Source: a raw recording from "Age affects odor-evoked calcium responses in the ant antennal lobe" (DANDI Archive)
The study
The authors image odour-evoked calcium signals in the antennal lobe of living clonal raider ants (Ooceraea biroi, clonal line B) and ask whether odour coding differs between ants about two weeks old (nurse-like) and two months old (forager-like). Stimuli are five general odorants, two alarm pheromones or paraffin oil solvent; odorants are at 3% or 48%.

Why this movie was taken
It is one trial of many, not chosen for what it shows. An 18-day-old worker receives 48% 4-methyl-3-heptanol, an alarm pheromone, triggered from 2.4 to 7.4 s; arrival time at the antenna is not stated. GCaMP6s in Orco-positive olfactory sensory neurons reports calcium in their axons in the glomeruli. Right lobe; up is lateral, right anterior, though the picture may be rotated or mirrored. Top: mean of 4 planes, 25-70 µm deep; bottom: 85-130 µm. Left: fluorescence, contrast set separately per row; right: dF/F against the first 3 volumes (dark grey none, brighter a rise, black a fall). 40 volumes, 1.21 s apart, 0-47.18 s; 0.385 µm per pixel. Only 8 of 33 planes are used, so some glomeruli are missed. Planes are aligned in x and y only: depth shifts can cause flicker or mottling, and bleaching slow dimming.

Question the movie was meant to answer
Does fluorescence in the lobe change around the odour stimulus and, if so, where, when and in which direction?

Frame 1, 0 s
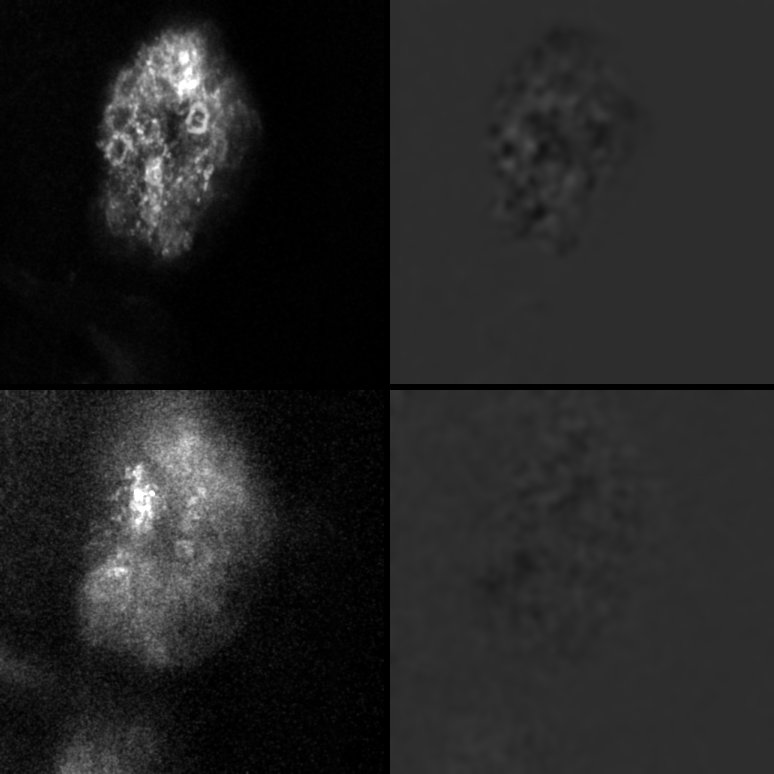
The antennal lobe is the ant's first olfactory relay, where sensory axons from the antenna sort into glomeruli, about 500 in this species. In insects generally, neurons expressing the same odorant receptor converge on one glomerulus. An odorant opens the cation channel formed by that receptor with Orco, spikes travel to the axon terminals, and calcium enters to drive transmitter release onto projection and local neurons. GCaMP6s reports that presynaptic calcium, so the trial asks which glomeruli 4-methyl-3-heptanol recruits. Earlier work in this species found that alarm pheromones activate only a few.

The stimulus has not yet been triggered, so the lobe is at rest. Sensory axons fill the shallow lobe, and several glomeruli appear as bright rings around dark cores, which fits terminals concentrated in an outer rind, as in other Hymenoptera. Deeper down, a compact bright cluster stands out from hazier neuropil, where scattering probably blurs glomerular borders. This resting brightness reflects reporter amount and basal calcium together, so bright glomeruli need not be active ones. No glomerulus stands out in dF/F: the fine mix of small rises and falls, stronger in the shallow planes, more likely reflects slight tissue movement and noise than firing, since this volume is part of its own baseline.

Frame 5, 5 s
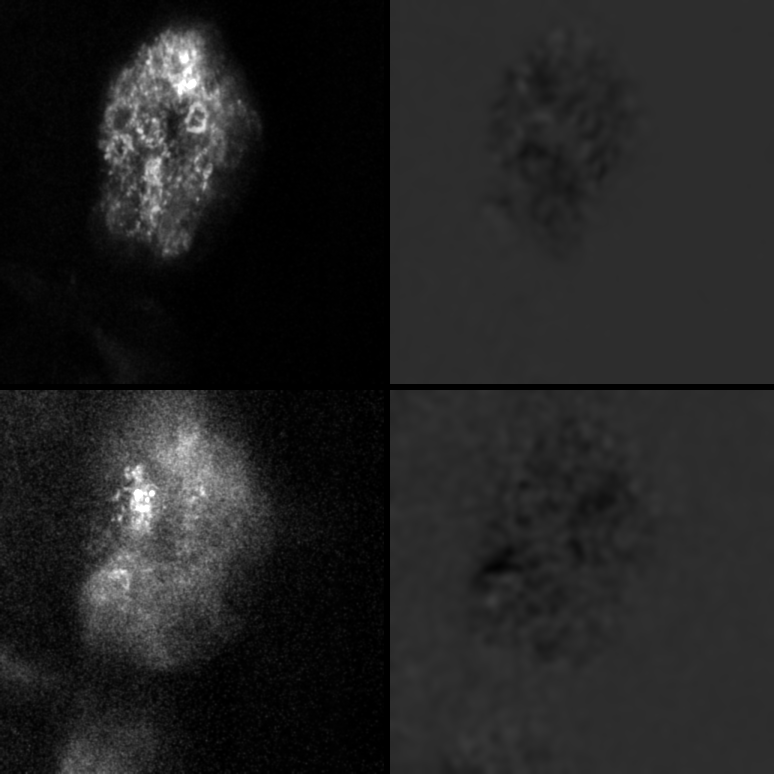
About 2.6 s after the trigger, the sensory axons show no clear odour-evoked calcium rise in either depth range. Either the pheromone has not yet reached the antenna in effective amounts, or its glomeruli respond weakly, later or outside the sampled planes.

What changes instead is mostly a fall. From about 4 s the deep neuropil dims along a narrow band beside its bright-edged glomerular region, with a small rise right next to it, and by 5 s a broader, weaker fall covers much of the lobe. A paired fall and rise at an edge is what a shifting lobe would produce. Glomeruli also change outline: one shallow ring breaks up, and a small deep ring fades. So the brain has probably moved slightly in depth, perhaps with haemolymph pumping or muscle contraction. Because the fall follows the trigger, reduced resting activity in some axons cannot be excluded, but its shape favours movement, with bleaching perhaps adding to the diffuse part.

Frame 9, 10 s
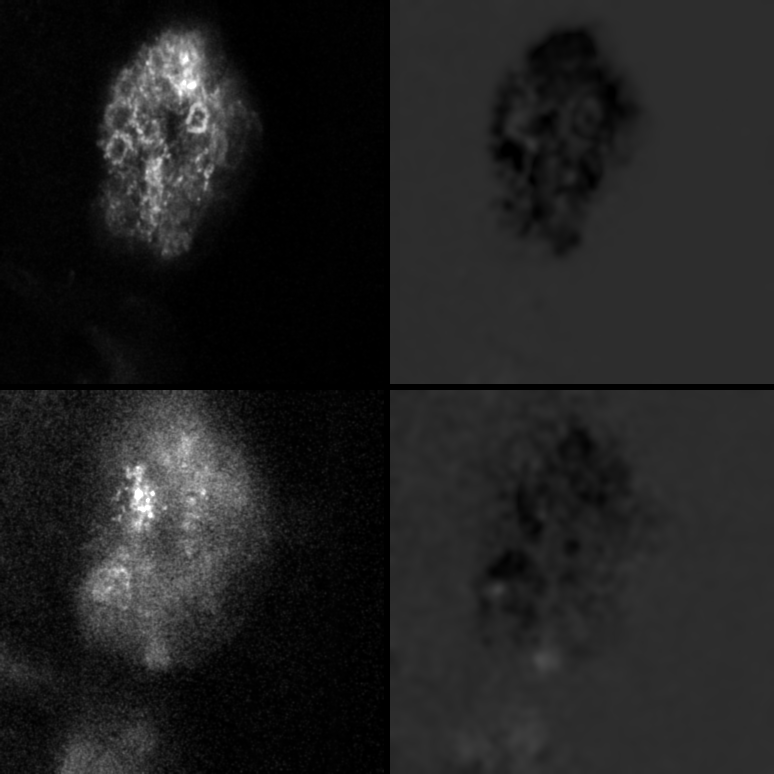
A small patch of sensory axons at the deep lobe's edge, nominally the medial one, begins an apparent odour response. Its fluorescence stands about 16% above baseline by 8 s and 30% by 10 s, while most of the lobe falls. The brain takes up nearly the same displaced position at 6 and 10 s, with the same shallow rings in view, yet the patch was below baseline at 6 s. Displacement therefore does not explain it well. A rise starting about 5 s after the trigger also occurs here in another trial of this ant with the same pheromone but not in its solvent trial, which suggests that odour takes several seconds to reach the antenna.

Beyond the medial edge, a compact spot outside this lobe brightens in step with the patch, unlike the tissue beside it, which had brightened with displacement at 6 s. The spot may be a matching glomerulus in the opposite lobe, driven by the other antenna, but the movie does not identify it. A second rise stays beside the deep fall and is harder to separate from movement.

The widespread fall is probably brain movement. Shallow dF/F drops sharply at 6 s, largely recovers at 7 s and drops again by 10 s, while a broken-up shallow glomerular ring becomes whole again. Bleaching cannot reverse like this, and inhibition of so many axons would be unlikely to switch this abruptly.

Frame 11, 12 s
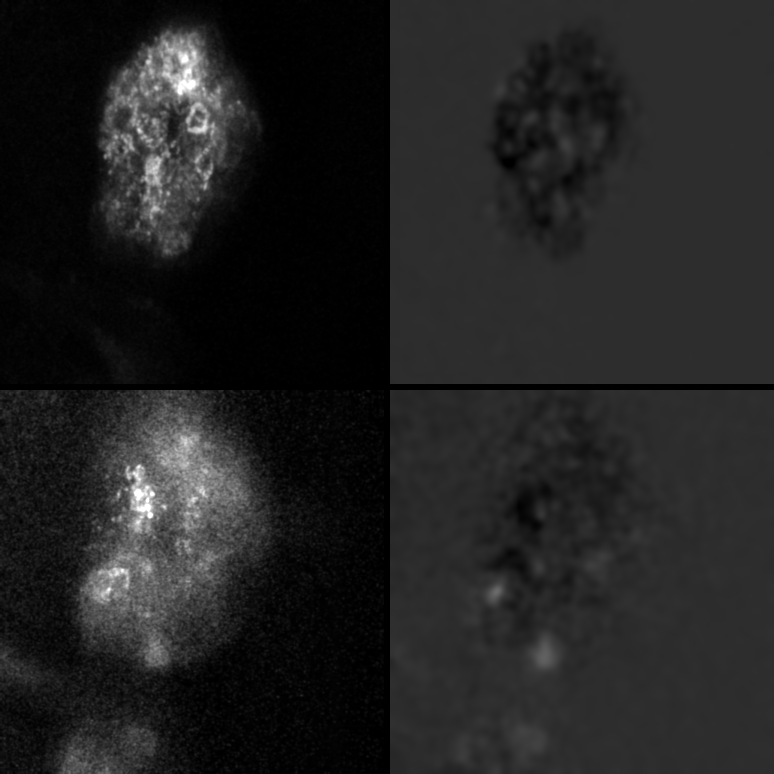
The small group of sensory axons at the deep lobe's nominal medial edge keeps its calcium signal, so the case for an odour response is now stronger. Its rise grows from about 50% at 11 s to 64% at 12 s in the same place, while the falls elsewhere weaken and change pattern. Since the rise began about 5 s after the trigger, a 5 s pulse delayed in delivery could still be reaching the antenna now, so signalling after the trigger ended need not mean unusually persistent firing. The compact spot outside the lobe stays raised alongside it, as it also does in this ant's other trial with the pheromone. Two fainter rises start to appear, one toward the nominal anterior side and one at the posterior edge, so more than one glomerulus may be recruited.

The second rise, on the bright-edged deep glomerulus, is less convincing. It shifts and narrows onto the rim as that ring blurs at 11 s and sharpens at 12 s, with a fall still beside it, as a moving edge would produce. The shallow axons show no comparable focal rise: their fall eases at 11 s, then turns patchy as ring outlines change, again pointing to brain movement.

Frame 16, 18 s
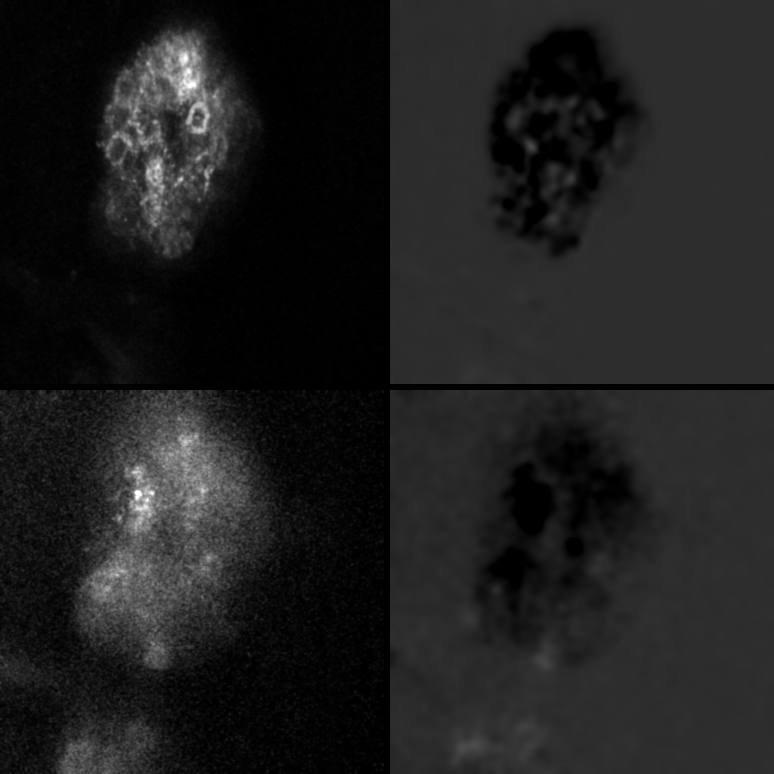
The small group of sensory axons at the deep lobe's nominal medial edge probably passes the peak of its calcium response here. Its dF/F stays high to about 13 s, then eases slowly through 17 s in the same place while glomerular outlines nearby hold fairly steady. That course fits receptor firing waning as odour clears, with GCaMP6s decay stretching the tail. Weaker rises on the nominal anterior side and at the posterior edge, and the compact spot outside the lobe, are all raised over the same seconds. All three also rise in another pheromone trial of this ant and not in its solvent trial, so a few glomeruli probably respond.

At 18 s the brain apparently jumps in depth. Within one volume, shallow axons resolve into a different set of rings, including a clear one at the nominal posterior margin; the deep bright-edged glomerulus blurs, and some tissue outside the lobe changes pattern. The deep, lobe-wide fall is therefore unlikely to be inhibition, and the medial patch's sudden weakening cannot be read as calcium decay: it stays as far above its surroundings as just before the jump. The second rise nearly vanishes with its blurred rim, supporting a movement origin. The compact deep cluster has been falling gradually since about 10 s; drift, bleaching or lower resting calcium could each explain that.

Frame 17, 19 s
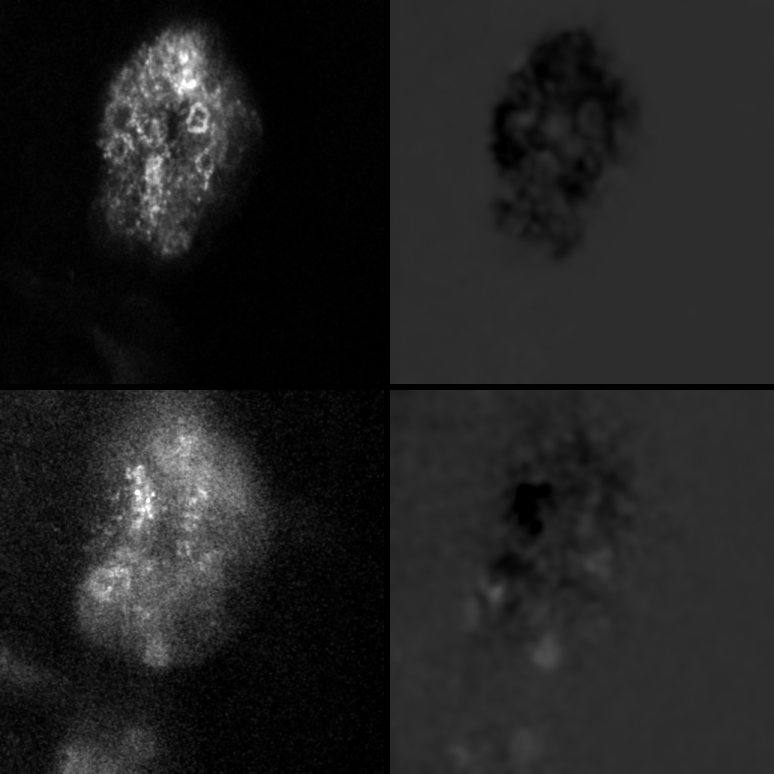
The brain mostly returns from its brief depth jump, and the small group of sensory axons at the deep lobe's nominal medial edge again shows raised calcium. Its dF/F becomes a compact, rounded patch once more as the lobe-wide deep fall lifts within one volume and the deep glomerular borders sharpen. The weakening at 18 s was therefore largely displacement. A signal that outlasts the jump is easier to explain by glomerular activity still elevated about 12 s after the trigger ended, although a lasting offset from the baseline position could still contribute.

The rise on the bright-edged deep glomerulus also returns as its rim sharpens, still paired with a fall, so it continues to track position. The return is incomplete: shallow axons remain below baseline, though less deeply and patchily, while the clear posterior ring breaks up. The compact deep cluster stays strongly reduced even though it is sharp again, so the 18 s jump alone does not explain its fall; slower drift, bleaching or lower resting calcium remain possible.

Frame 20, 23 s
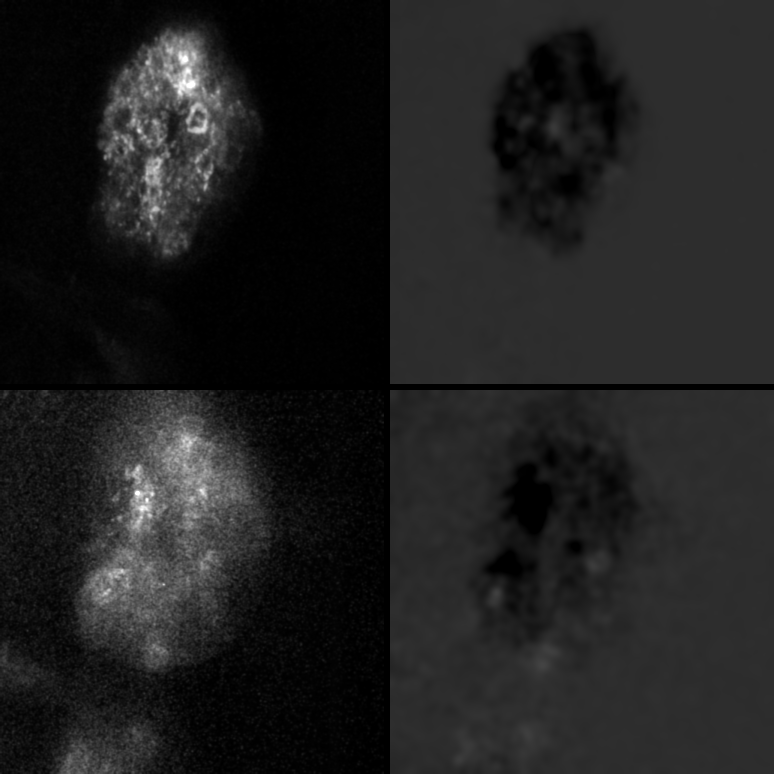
The sensory axons at the deep lobe's nominal medial edge probably keep much of their raised calcium, although their patch dims. It is clear in dF/F at 21 s, weaker at 22 s and faint and diffuse at 23 s, dropping from about 37% to 22% above baseline, but the neuropil around it dims by a similar amount. Against those surroundings the patch hardly changes, so renewed depth drift, rather than receptor firing ending, explains most of the loss. The compact spot outside the lobe also stays raised.

The compact deep cluster's fall spreads, as does the one beside the bright-edged glomerulus, whose adjacent rise shrinks. A faint rise toward the nominal anterior side stays in place throughout, with a small fall beside it by 23 s. Displacement could shape its border, but the same focus rises in another pheromone trial of this ant and not in its solvent trial, so a second, weakly responding glomerulus is plausible. The posterior-edge rise also continues, with some fluctuation.

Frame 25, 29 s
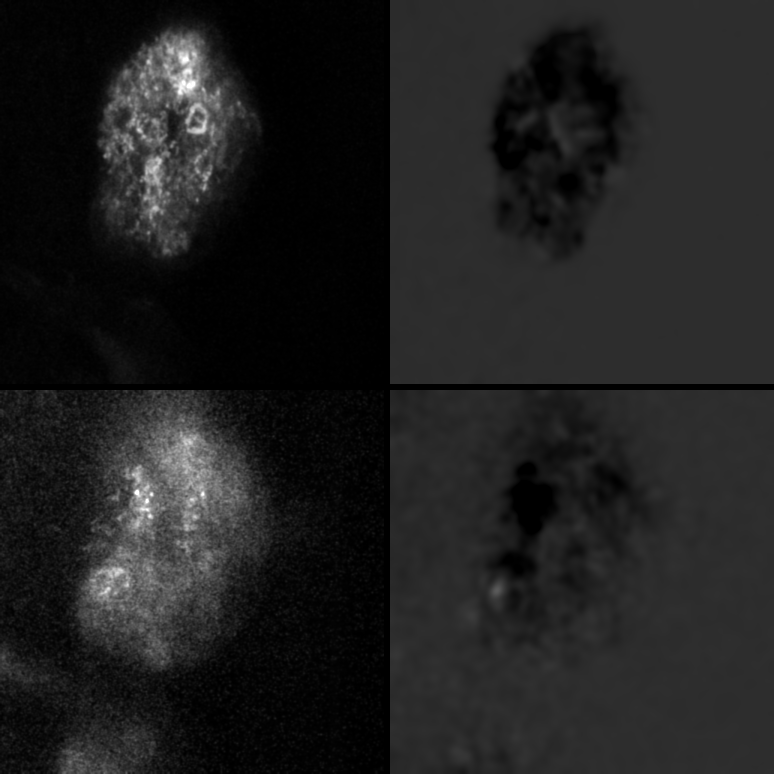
The sensory axons at the deep lobe's nominal medial edge return to about baseline calcium by 29 s, some 22 s after the trigger ended. Their patch regains a compact shape at 24 s, weakens by 25 s and has essentially gone by 29 s, when the matching glomerulus-like spot has also blurred into the neuropil. The faint anterior rise and the compact spot outside the lobe fade over the same seconds, which fits an odour response ending as receptor firing stops and calcium is cleared from the terminals. The surrounding neuropil is below baseline, so a small residual elevation may be masked, and depth drift makes the loss uneven. The weak rise at the posterior edge fades least, staying about a quarter above baseline, so it either decays more slowly or is partly an edge shift.

The rise on the bright-edged glomerulus strengthens instead, as its outline sharpens with the fall still beside it. A late odour response here is unlikely; its rim has probably moved into better focus. The compact deep cluster stays sharp but strongly reduced, so its loss looks lasting rather than a brief jump, with bleaching, drift or lower resting calcium unresolved. Shallow axons keep a patchy fall with mostly steady rings and no new focal rise.

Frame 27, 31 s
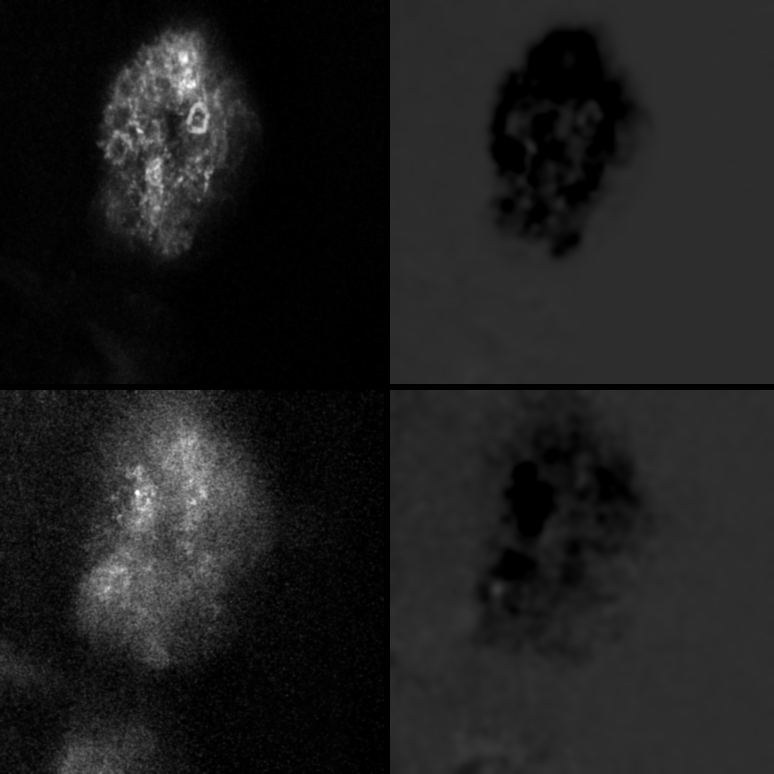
The brain probably jumps in depth again at 31 s, so the broad loss of signal is unlikely to be axons falling silent. At 30 s the shallow sensory axons change little, but one volume later their fall deepens across most of the lobe while a ring emerges at the nominal posterior margin and the deep bright-edged glomerulus blurs. This resembles the 18 s jump, and tissue outside the lobe changes again too. The repeat suggests that the brain revisits a similar displaced position, perhaps through muscle contraction or haemolymph pumping.

The deep fall had already begun to spread on the nominal anterior side at 30 s, so some slower drift may precede the jump. The rise on the bright-edged glomerulus shrinks in both volumes, further weakening the case for a late odour response there. Axons at the deep medial edge show no renewed calcium rise, though a weak one could be hidden by the displacement.

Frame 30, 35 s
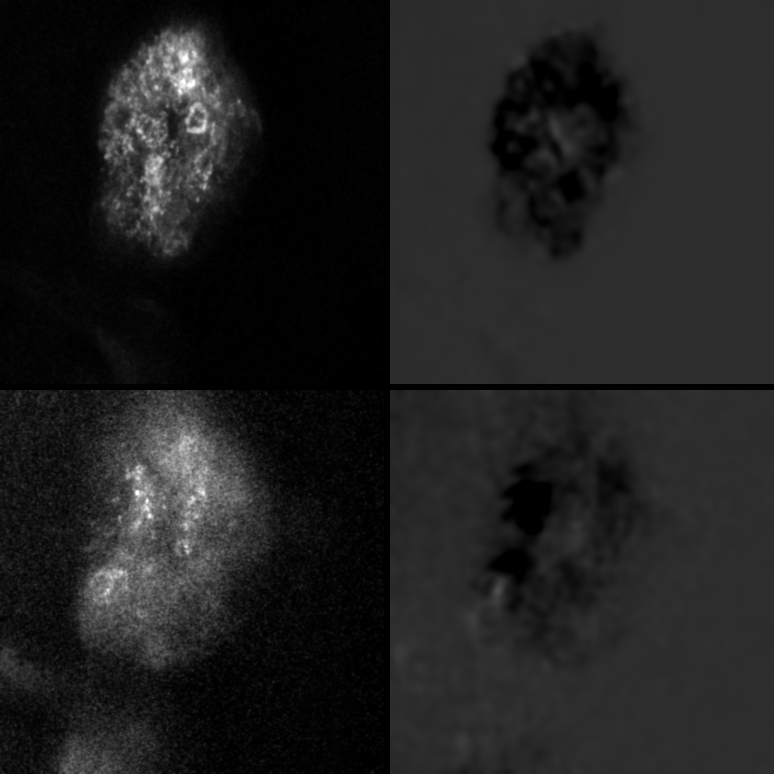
The brain keeps moving between positions, so the sensory axons' signal falls and recovers without a matching change in firing. The loss across both depths eases at 33 s, deepens again at 34 s and eases at 35 s. The posterior shallow ring is clearest in the volumes with the deepest fall and breaks up by 35 s. Such rapid reversals rule out bleaching as their cause and make lobe-wide inhibition unlikely; rhythmic muscle contraction or haemolymph pumping would fit, though the rhythm is sampled too coarsely to tell.

Axons at the deep medial edge show no renewed calcium rise even at 33 and 35 s, when displacement is milder, so a late response hidden there is now less likely. The small rise on the bright-edged glomerulus persists but changes shape as its rim sharpens, still beside a fall. The compact deep cluster stays strongly reduced in every position, narrowing to a string of puncta at 35 s, when a small central ring also sharpens. Its loss outlasts the jumps, but slower drift, bleaching and lower resting calcium remain unseparated.

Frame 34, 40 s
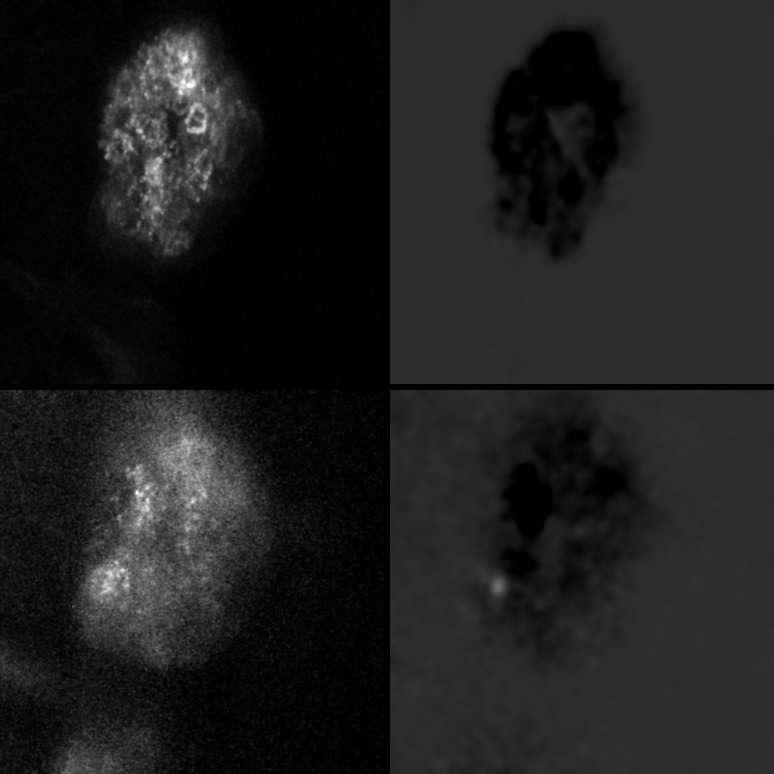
The brain probably settles slowly toward a new resting position, so the renewed loss of signal need not mean that sensory axons fire less. The shallow fall deepens at 36 s, eases slightly at 38 s, then spreads to most of the lobe by 40 s, strongest laterally. Unlike in the earlier jumps, the nominal posterior ring does not become whole again, so the brain has not returned to its displaced position; slow drift, with bleaching perhaps adding to it, fits better. Deeper down, the small central ring and nearby puncta blur.

The bright-edged deep glomerulus behaves differently this time. Its rise condenses into a small round spot that strengthens by 38 s and lasts to 40 s, while its ring fills with puncta. A cut nearer the glomerulus's cap, through its terminal-rich rind, would look like this, with the fall still alongside. Unlike in earlier displacements, the rise grows rather than shrinks, so spontaneous calcium activity is also possible; a delayed odour response over 30 s after the trigger ended is unlikely. Axons at the medial edge stay without a renewed rise, and the compact cluster remains strongly reduced.

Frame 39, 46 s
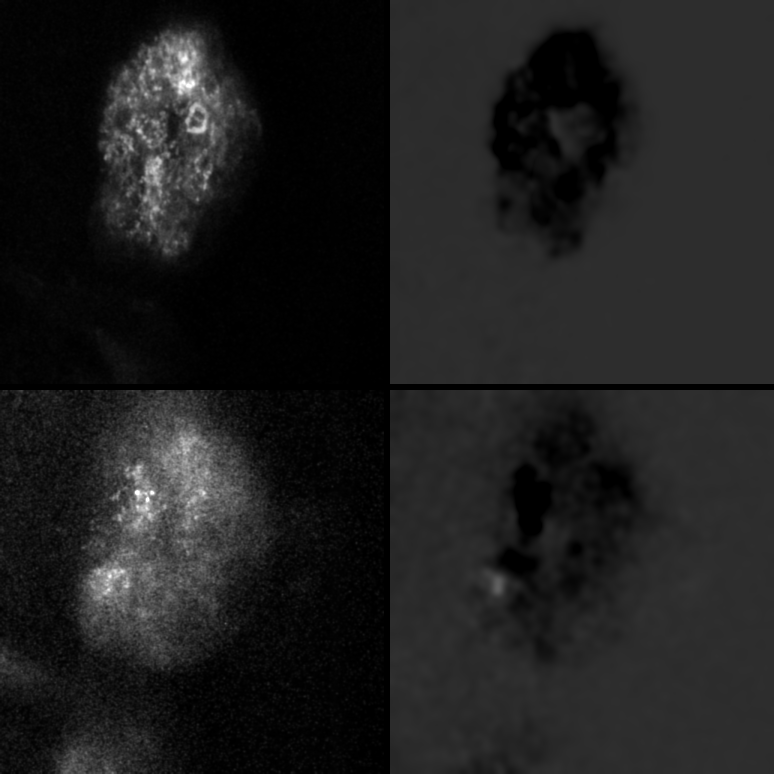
The sensory axons remain near a shifted resting position, with no new odour response about 39 s after the trigger ended. The shallow fall persists with only small fluctuations, but it is uneven: one bright-ringed glomerulus and its surroundings stay closer to baseline while neighbours have fallen about twice as far. Uniform bleaching would not leave such an island, so displacement probably contributes most.

Within the compact deep cluster, several very bright puncta stand out at 44 s and persist through 46 s. They are probably axonal swellings or terminals coming back into focus, since the cluster's dF/F stays strongly reduced; local calcium activity in a few axons remains possible.

The rise on the bright-edged glomerulus stays strong at 41 s and broadens through 44 s, then weakens at 45 to 46 s as its puncta-filled appearance gives way to a clearer rim. That tracking of outline weakens the suggestion of spontaneous activity, without excluding it. Axons at the deep medial edge stay without a renewed rise, and so do the anterior, posterior-edge and outside spots that had risen with them.

